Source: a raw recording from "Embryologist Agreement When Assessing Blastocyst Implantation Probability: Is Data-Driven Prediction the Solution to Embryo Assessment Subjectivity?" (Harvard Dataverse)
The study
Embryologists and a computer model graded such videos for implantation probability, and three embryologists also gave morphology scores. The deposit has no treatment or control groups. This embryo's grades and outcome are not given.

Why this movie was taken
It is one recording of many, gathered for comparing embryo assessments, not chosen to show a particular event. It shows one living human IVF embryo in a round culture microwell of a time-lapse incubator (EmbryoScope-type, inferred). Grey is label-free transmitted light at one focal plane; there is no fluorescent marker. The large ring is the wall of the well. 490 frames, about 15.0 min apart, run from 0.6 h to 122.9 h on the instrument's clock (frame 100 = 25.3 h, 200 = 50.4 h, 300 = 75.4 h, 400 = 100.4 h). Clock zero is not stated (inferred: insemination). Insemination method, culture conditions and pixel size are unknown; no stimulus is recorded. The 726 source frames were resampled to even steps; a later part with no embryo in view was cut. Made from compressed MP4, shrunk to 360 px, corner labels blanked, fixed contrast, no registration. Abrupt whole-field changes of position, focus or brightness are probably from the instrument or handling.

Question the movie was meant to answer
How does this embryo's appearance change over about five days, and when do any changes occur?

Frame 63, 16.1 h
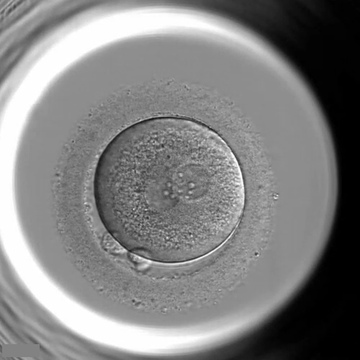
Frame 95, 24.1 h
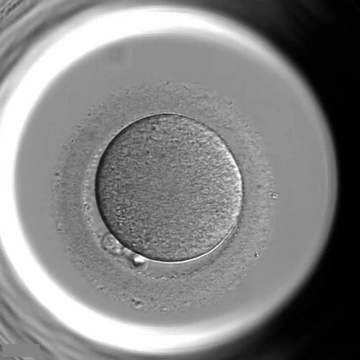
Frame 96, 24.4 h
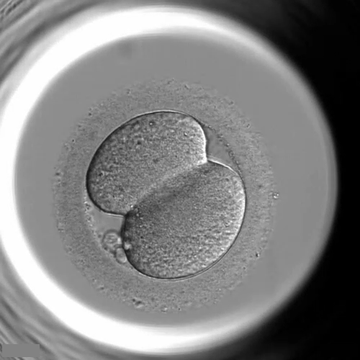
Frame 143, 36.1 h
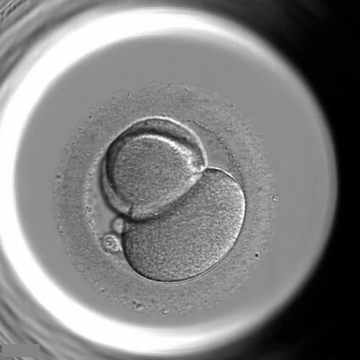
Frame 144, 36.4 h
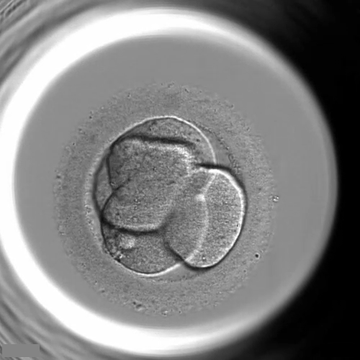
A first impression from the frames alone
Both sister cells hold several nuclear profiles, lost almost together before division, with single profiles later. Frames: from 28.4 h both cells show clusters of small rounded clear areas. They vanish within about one frame of each other, at 34.4–34.9 h, about 1.5 h before cleavage. At 44.1 h two later cells each show one profile. Known: multinucleation is common in two-cell human embryos and can resolve. Inference: chromosomes in separate envelopes in both sisters point to a shared cause in the first mitosis, such as a faulty spindle or incomplete fusion of nuclear envelopes, not two independent accidents. Near-simultaneous envelope loss suggests one cytoplasmic cell-cycle signal per cell governs all the small nuclei. Two of the four later cells were hidden, so resolution is not shown.

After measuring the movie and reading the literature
Several nuclei in both two-cell-stage cells
At the two-cell stage both cells of this one human embryo appear to hold about three small nuclei instead of one, and all of them vanish within about half an hour before the cells divide, a common and already described error of the first division.

First, what cannot be tested: the movie has one focal plane and no chromatin or spindle label, so the cause is untested; and 'single profiles later' is readable in only one of four later cells.

This embryo began as a two-pronuclear zygote. Both pronuclei disappeared between frames 88 and 89, and it cleaved into two similar cells. No nuclei are visible just after cleavage (frame 98). During interphase both cells (2 of 2, in one embryo) acquired several small rounded nuclei: at least three in the lower cell, about three, less sharply, in the upper. A ring detector that recovers the pronuclei returns the lower-cell positions from frame 117 to 137, the third only weakly; in the upper cell it is spoiled by the cell border.

The upper cell lost its set between frames 136 and 137, the lower between 137 and 138 (34.4-34.9 h). Relative to 28-54 cytoplasm discs in the same cell, nuclear texture stepped from 1.43-1.86 to 1.07 (upper) and from 1.17-1.48 to 0.75 (lower). In the lower cell three of three nuclei fell in the same 15-minute step; in the upper, one disc fell a frame early. Against the reading, single discs often overlap cytoplasm texture, and cytoplasm texture itself falls at loss. Cleavage followed about 1.5 h later in the same order.

Processing is an unlikely source. The frames are single raw planes, not projections. My averaging spans at most three frames, and single frames show the outlines. Compression streaks frame 140, but its neighbours also lack nuclei. Resampling could shift a loss time by about one frame, so the one-frame stagger is marginal.

None of the three other movies lets both sister cells be scored; one SIXD_1192 cell shows a single nucleus at first (also 9, 10, 16, 17).

The phenotype is known. In 2331 two-cell embryos 14.2% were multinucleated, 54% of them in one cell only (PMC11805727). By my calculation double cases are about six times commoner than independence gives, but selected transferred embryos sit near independence (PMC9498959). Live imaging links multinucleation to defocused first spindles, with fewer multinuclear embryos after the second mitosis (PMC11199590). The reader's mechanism is thus plausible and published, not shown here.

The deposit record does not mention the event; the source paper was not found in the open literature. In sum, a real but ordinary case.

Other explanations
1. One lobed nucleus per cell seen in section, about 7%. For: single plane, touching profiles. Against: individual lower-cell outlines at frames 119 and 137 with cytoplasm between them.
2. Vacuoles or clear organelle patches, under 3%. Against: loss before cleavage in both cells; the vacuole-like body in XEIC_820 stays visible in frames with no nuclei.
3. Compression or focus artefact, under 3%. Against: stable centres over about 20 frames; a ratio to cytoplasm of the same cell removes the global texture fall; the two cells step one frame apart. Frame 140 is streaked by compression, but 138, 139 and 141 also lack nuclei.
4. Cause: incomplete nuclear-envelope fusion after normal segregation, about 20%. Two independent accidents, about 10%. Three pronuclei: disfavoured, two are seen.
5. Published counts on the shared-cause idea disagree. PMC11805727: 331 of 2331 multinucleated, 54% in one cell only; I calculate about 152 with both cells affected against about 25 under independence, though patient or oocyte differences could contribute. PMC9498959, transferred embryos: 21.8% one, 2.0% both, near the roughly 1.7% I calculate for independence, in a selected group.

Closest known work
Nearest: PMC11805727 (opened). 2331 two-cell embryos by time lapse; multinucleation is more than 2 equally sized nuclei, with a class for both cells (2MULTI2). 14.2% were multinucleated, 46% of those in both cells. Blastocyst formation 27.6% with errors in both cells, 58.6% in mononucleated embryos. Same: phenotype, imaging. Differs: a cohort, and no timing of envelope loss in the passages read. Left over as new: only this embryo's one-frame timing, which is expected behaviour.

PMC11199590 (opened): live DNA and tubulin imaging; 81% multinuclear at two cells, 35% at four; defocused poles linked to multinucleation, and many multinuclei become mononuclei after the second mitosis. It supplies the mechanism and resolution not shown here.

PMC9498959 (opened): 96.6% of embryos with nucleation errors had them at two cells; 89.6% of errors were no longer seen at four cells. Transferred embryos only.

PMC4074839 (opened): 25% multinucleation by time lapse; over 40% of embryos with multinucleation or reverse cleavage made freezable blastocysts.

PMC13490168 (opened): poorest cleavage-stage transfer outcome with both blastomeres affected.

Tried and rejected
A normalised ring score gave no separation: its null 95th percentile (0.52 upper, 0.43 lower) overlapped real profiles. An unnormalised, frame-averaged score replaced it and finds the known pronuclei, but it fails in the upper cell. Per-disc comparison with cytoplasm discs gave overlap for single discs; only the mean ratio and its step in time are used. The earlier idea that the upper cell shifts at frame 136 is not supported by rigid registration, though its contact face changes shape. Nuclear volume was not tested: single plane, unknown pixel size. First pronuclear crops in a check were misplaced; a check replaces them.

